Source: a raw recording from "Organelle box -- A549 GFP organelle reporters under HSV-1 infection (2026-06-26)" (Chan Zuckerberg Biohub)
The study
Live A549 human lung adenocarcinoma cells, each well carrying one GFP-tagged organelle marker, are left uninfected or infected with mCherry-tagged herpes simplex virus 1 (HSV-1) at MOI 3 and imaged on a spinning-disk confocal every 3 hours.

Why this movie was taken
It is one of 32 infected fields (wells B3, C3) filmed with this marker, beside 9 uninfected fields (well A3); nobody chose it for what it shows. This is well C3. Top left: GFP-tagged SLC3A2, a plasma membrane marker, as the archive's maximum projection, which may not span the cells' whole depth. Top right: label-free phase reconstructed from brightfield, one plane. Bottom left: the virus's mCherry, which fills infected cells, one plane. Bottom right: Hoechst (DNA), one plane. Seven frames, at 0, 3, 6, 9, 12, 15 and 18 h after virus was added; 0.352 µm per pixel. Fluorescence is shown with gamma 0.7 and fixed contrast; the brightest parts can saturate. Bleaching, drift and focus are not corrected. Cells can move, divide or detach unseen between frames, and fields of one well may overlap.

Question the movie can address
Do the membrane marker, cell shape, viral mCherry and nuclear DNA stain change over 18 h after virus is added, and if so when and in which cells?

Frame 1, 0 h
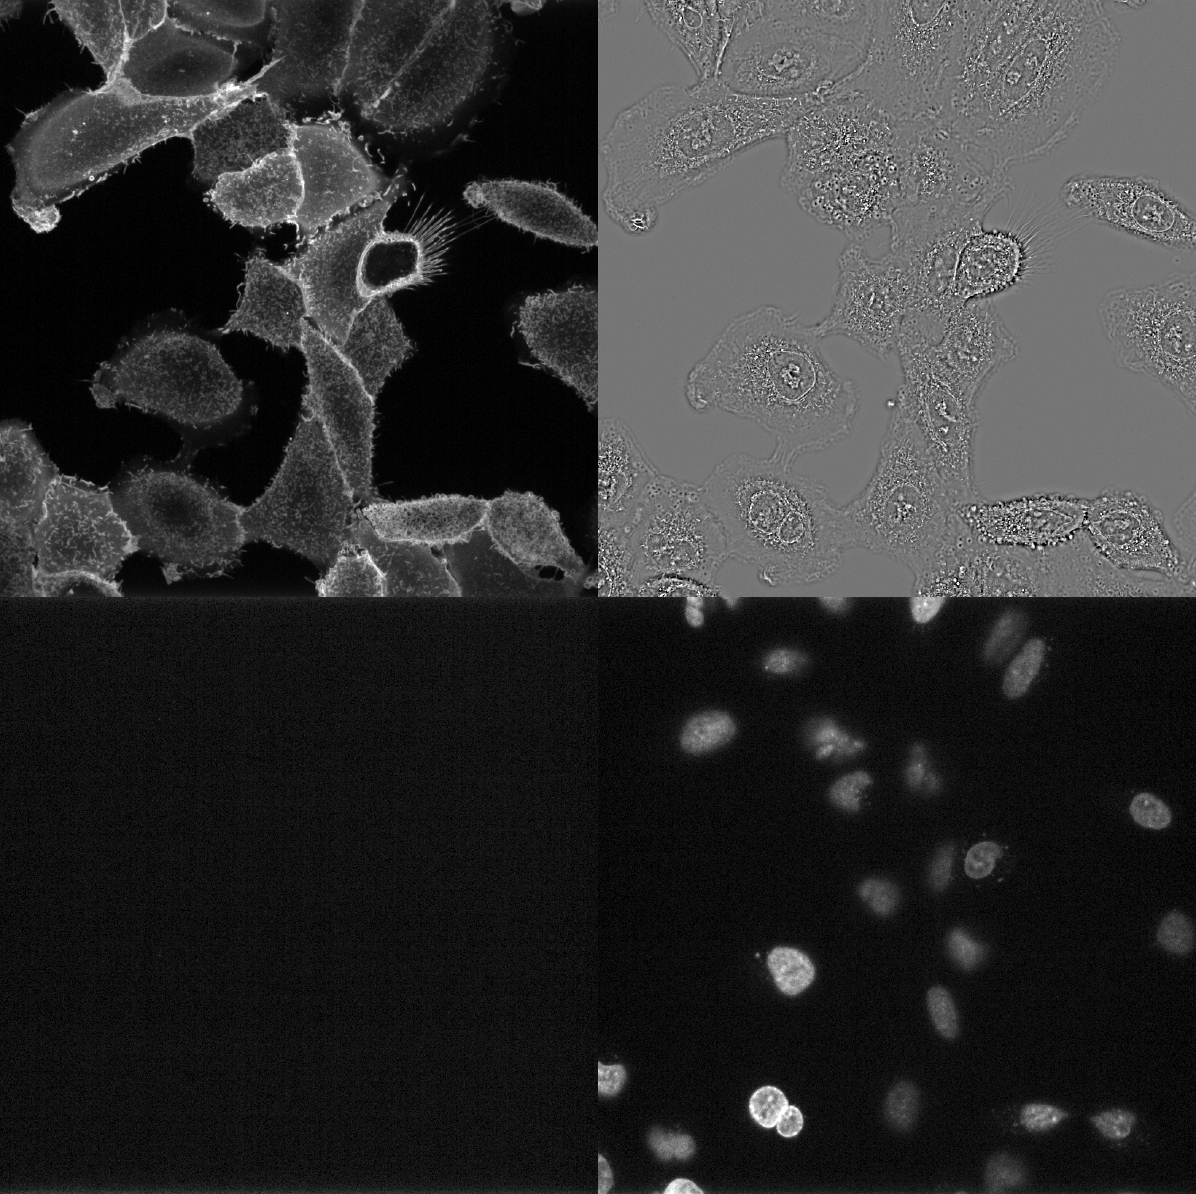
These A549 cells are lung epithelial tumour cells growing as a loose island with open gaps. Their surface is marked by SLC3A2 (CD98 heavy chain), which in other work is known to carry amino acid transporters such as LAT1 to the plasma membrane and to bind β integrins, linking nutrient uptake with adhesion. HSV-1 is known to enter by membrane fusion, send its genome into the nucleus, express genes in a timed cascade and remodel both chromatin and surface. Viral mCherry should report which cells have reached gene expression, so their membrane, shape and DNA can be compared with that onset.

At 0 h no cell shows mCherry above background, as expected before viral genes have been expressed; this does not tell us which cells have taken up virus. Most cells are flat and spread, SLC3A2 marking short microvillus-like projections and brighter borders where neighbours' membranes adjoin. Nuclei are mostly oval with visible nucleoli, but some are lobed, and one cell holds two unequal nuclei. One compact cell bears long, fine spikes on its free side, probably retraction fibres or filopodia, and a few others are narrow and thick. This variety precedes detectable infection, so later rounding or odd nuclei cannot automatically be blamed on virus.

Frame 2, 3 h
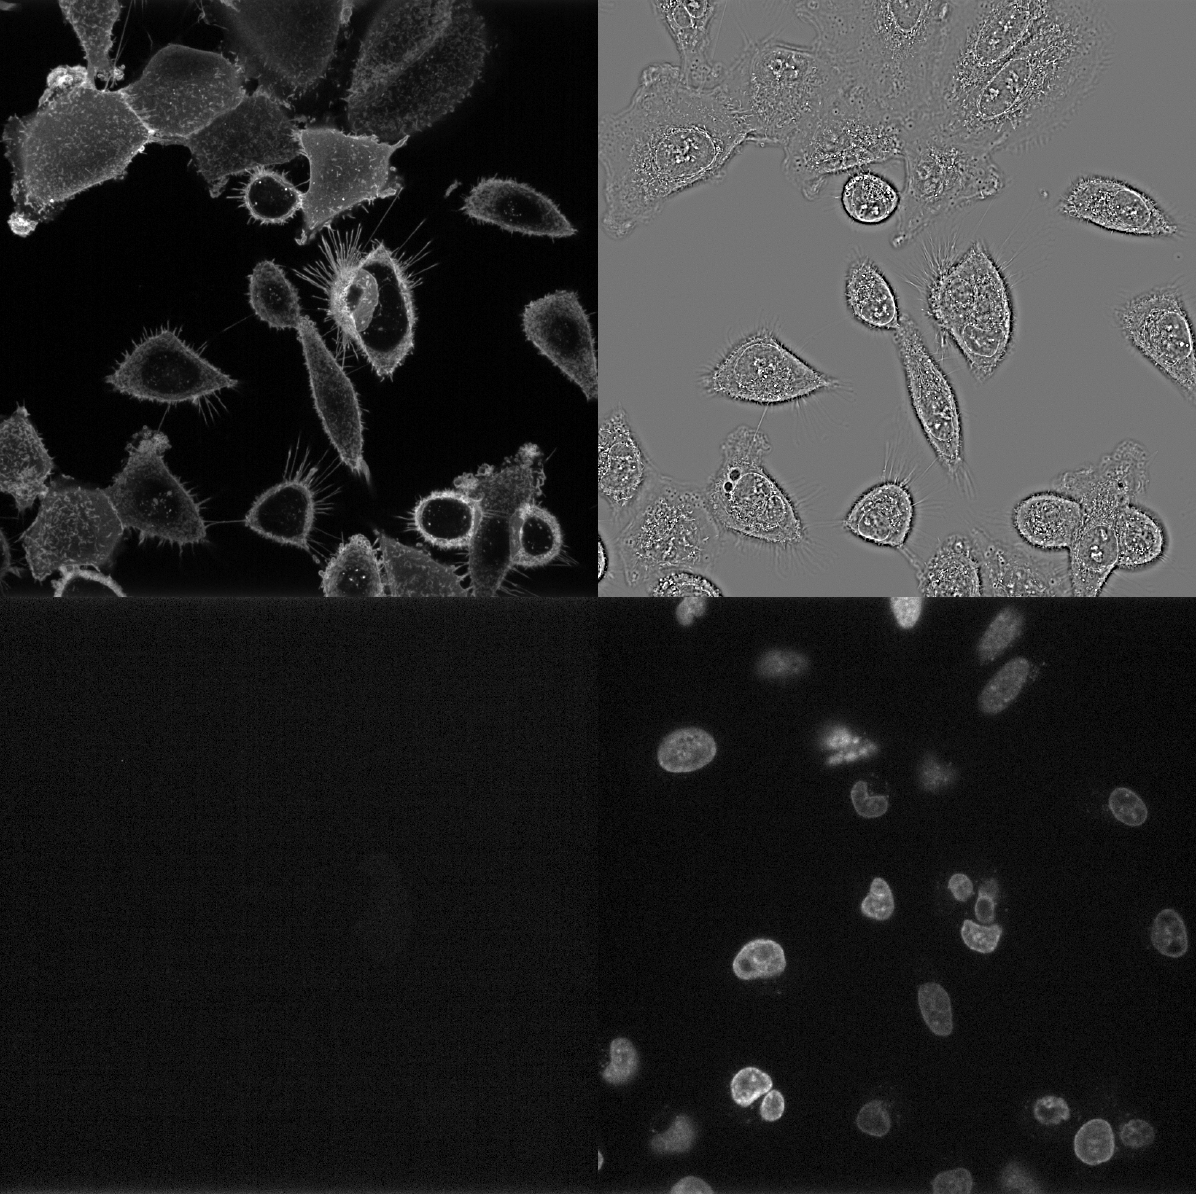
Many cells in the island's loose middle and lower parts have pulled in their margins and separated, so the tissue is losing adhesion and spread area before viral mCherry is clear. Former neighbours now stand apart as compact, spindle-shaped or rounded cells, with straight SLC3A2-lined threads extending into ground they probably occupied. This favours retraction fibres over newly growing filopodia, while upper cells remain flat and joined. Cell-covered area falls from about 59% to 49% of the field, whereas three uninfected fields gain cover over the same interval, so adding virus is the likelier trigger, although wells may be handled differently. Actomyosin contraction with weakened focal adhesions could produce it.

Dark centres in the rounded cells probably mean the projection misses their tops, not that SLC3A2 has left the surface; the puncta there may be endosomes.

mCherry is only just above background in the large thick cell overlapping a spiky neighbour, perhaps the first expression. The spiky cell lacks it, so their cytoplasms are still separate. The large cell holds two nuclear bodies where two flat cells lay beside the spiky one at 0 h, so those two may already have fused; overlap or a lobed nucleus is possible. Several other nuclei are notched or crescent-shaped, which squeezing during retraction could explain.

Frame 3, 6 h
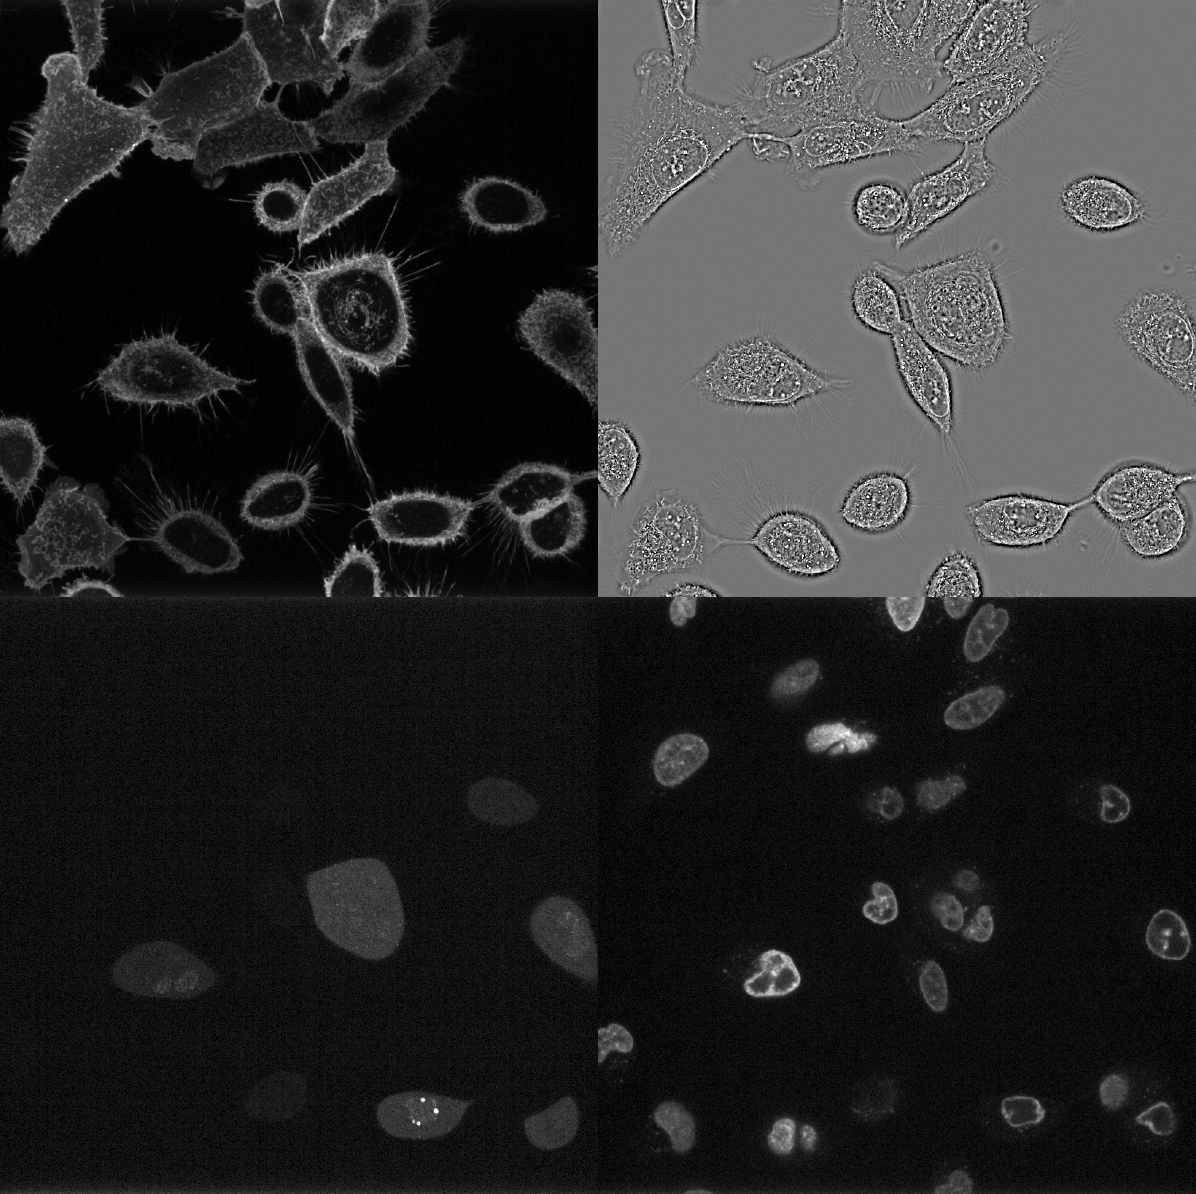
Infected cells are now clearly making viral protein, but not in step. mCherry fills the large central cell, supporting its faint 3 h signal as first expression, plus five other retracted cells and, weakly, an oval one below. It is barely detectable in the central cell's left neighbour and in a small round cell above.

The central cell appears to have fused with its spiky neighbour. That neighbour no longer has an outline of its own, and one evenly mCherry-filled outline now holds three nuclear bodies, where three separate cells lay at 0 h. Engulfment or overlap is less likely, since neither readily gives even mCherry throughout. SLC3A2 threads swirl over these nuclei, perhaps internalised or folded membrane; HSV-1 is known to draw CD98hc to the nuclear membrane [PMC8146395], but this image cannot show that.

In at least five positive cells, Hoechst now concentrates at the nuclear rim and in a few clumps around a dark interior; the two at the right were more evenly filled at 3 h. HSV-1 replication compartments are known to push host chromatin outward this way [PMC8673650]. One lower cell also has bright mCherry puncta over its nucleus, perhaps viral assemblies or protein aggregates.

Still-joined upper cells lack clear mCherry, yet some are narrowing, and a lower-left cell has contracted, leaving retraction fibres, without mCherry. Rounding therefore does not require detectable expression.

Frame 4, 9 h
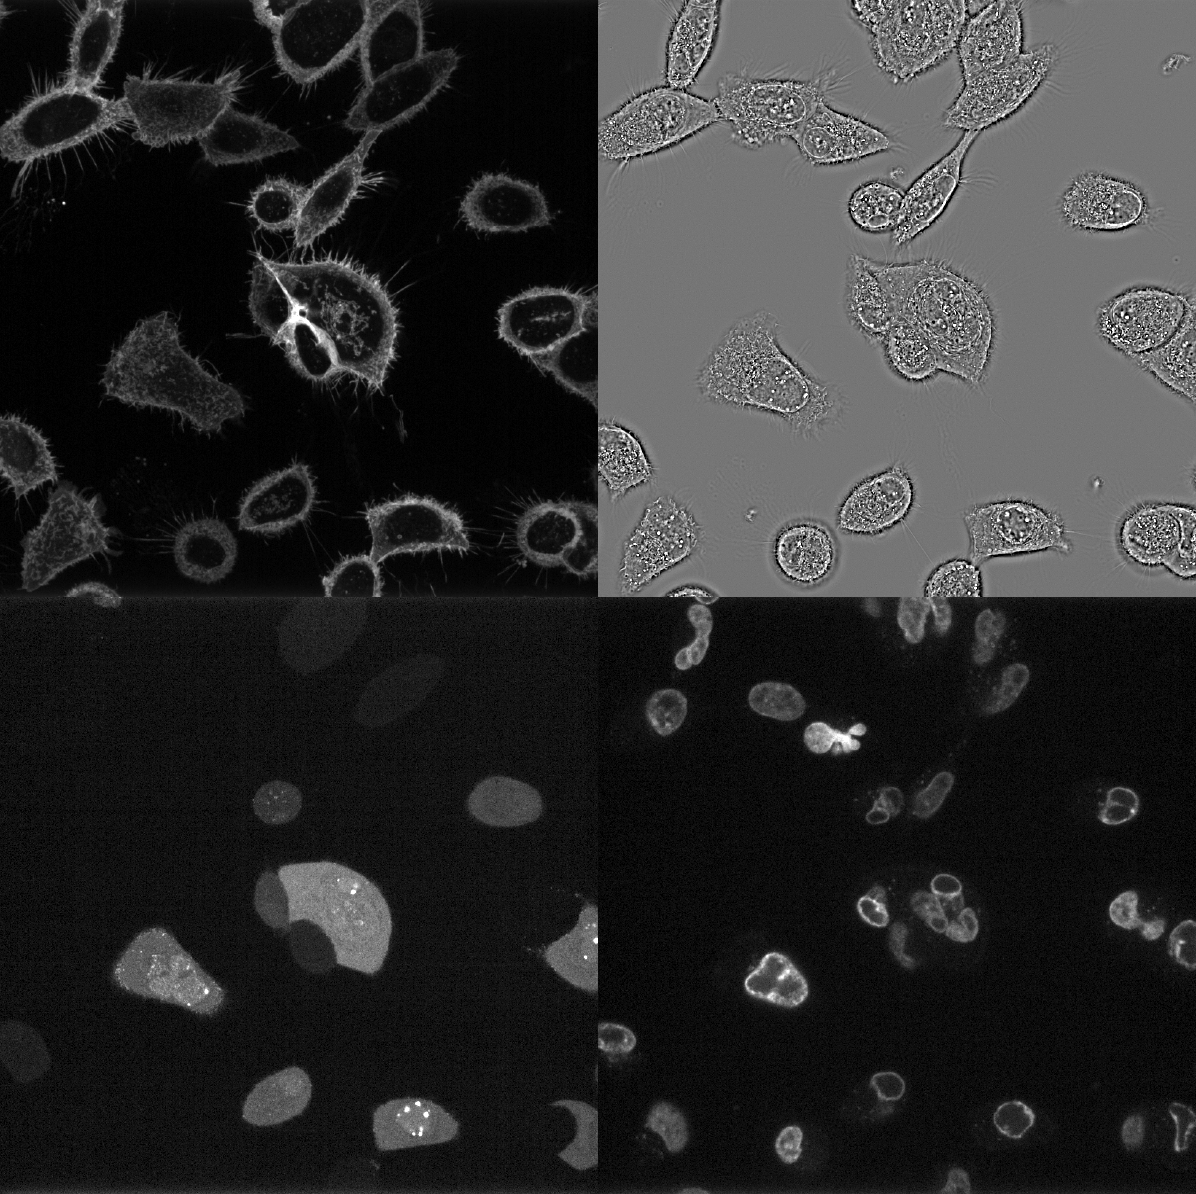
Viral protein is accumulating fast in the early cells while a second group becomes clear. The central cell's left neighbour and the small round cell above it rise from a bare trace at 6 h, and the lower neighbour, two upper cells and one at the left edge now show weak mCherry. The central cell brightens strongly but keeps a sharp step in mCherry against both neighbours, whose borders remain lined by SLC3A2. These cells have pressed together without mixing cytoplasm, so the merging that probably gave the central cell its several nuclei has not spread to them.

Puncta now lie over nuclei in several positive cells. In the lower cell they have grown inside a rounder, thinner Hoechst ring, consistent with an expanding viral compartment displacing chromatin. The oval cell nearby has gained a similar ring as its mCherry rose.

Shape still does not track expression. The upper-left cell contracts without mCherry, leaving retraction fibres, whereas the bright mid-left cell spreads again, from about 980 to 1,240 µm², so its adhesion is not simply being lost.

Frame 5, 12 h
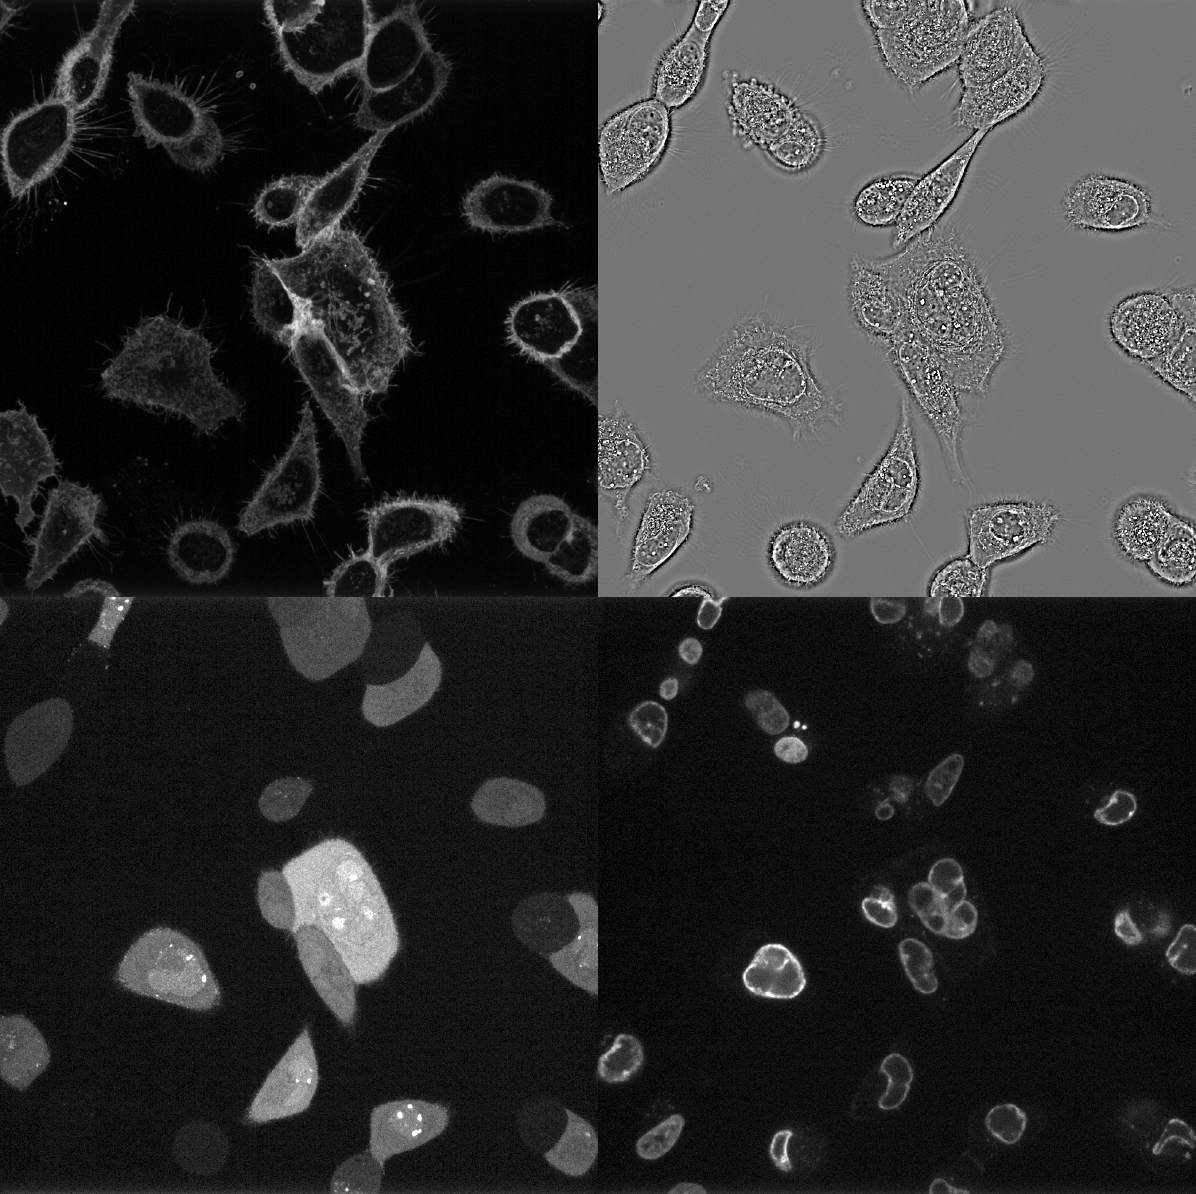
Viral expression has now reached most cells, and the later starters are catching up. mCherry rises strongly in the central cell's two neighbours and two upper cells, and appears weakly in the upper-left oval cell, the rounded right-edge cell and the round lower cell. The central cell and its neighbours keep sharp mCherry steps at their SLC3A2-lined borders, so they still look separate.

Nuclear remodelling accompanies this second wave: Hoechst now outlines a darker interior in the central cell's lower neighbour and forms a hollow crescent in the round lower cell, whose other nucleus seen earlier is not in this plane. About half of the nuclei that can be outlined are now rim-bright, against almost none in uninfected fields. mCherry foci enlarge within the central cell's rounded nuclear bodies, probably viral compartments or protein aggregates.

Infection is not simply rounding these cells. The lower neighbour and nearby oval cell elongate, and the central cell flattens, so they probably retain working adhesions. Meanwhile, an mCherry-negative upper-left pair contracts; one margin looks blebbed, and the bright lobed nucleus becomes rounder beside small Hoechst fragments. Early death or nuclear budding could explain this.

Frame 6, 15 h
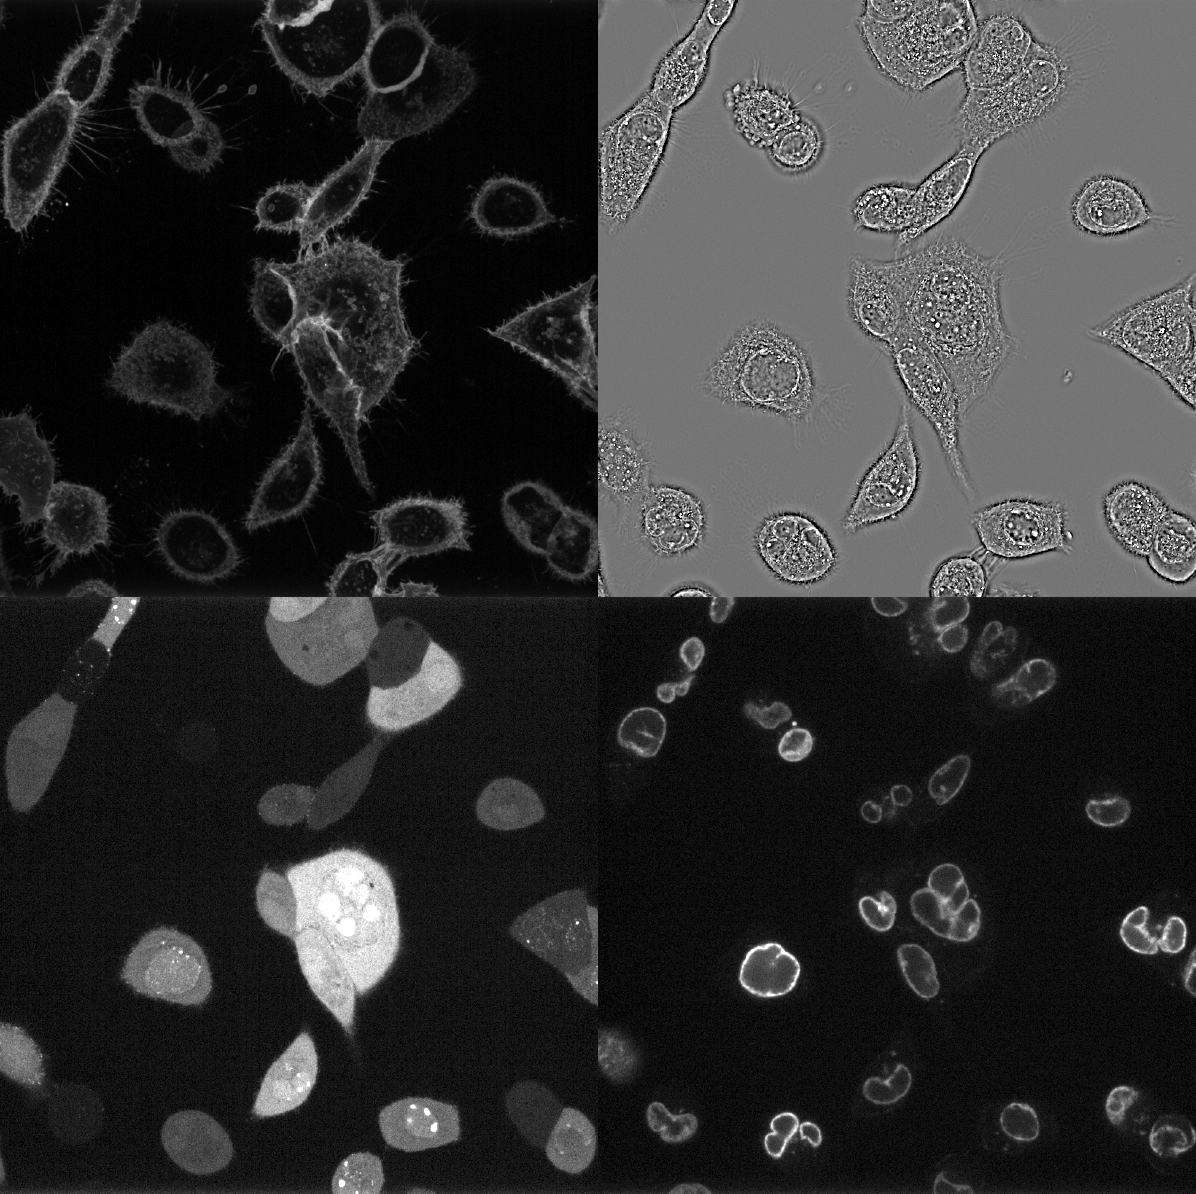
Viral expression is still spreading and has reached most of the remaining cells, but several early cells are levelling off. mCherry climbs steeply in the central cell's lower neighbour and in the outer upper cell, and first becomes clear in the spindle cell above the centre, the lower-left cell and, barely, in one of the upper-left pair. It changes little in the mid-left cell, the lower cell with puncta and the small round cell above the centre, so output probably reaches different ceilings in different cells. The upper-left pair still persists, so early viral remodelling now competes with my suggestion of death.

In the central cell, mCherry foci have swollen to fill much of the nuclear bodies, and the mid-left nucleus is now a smooth, thin Hoechst rim around an mCherry-rich interior. Both fit growing viral compartments pressing chromatin outward. The round lower cell's nuclei show hollow lobes as its mCherry rises.

Shape still varies: the mid-left and lower-left cells contract, but the round lower cell and outer upper cell broaden, and the rounded right-edge cell has probably flattened into a triangle. SLC3A2 still outlines them but dims. Thinner spreading could explain this in the broadened upper cell but not in the mid-left cell, which loses about a quarter of its total SLC3A2 signal while shrinking from about 1,280 to 1,010 µm²; bleaching, lost protein or projection depth remain possible.

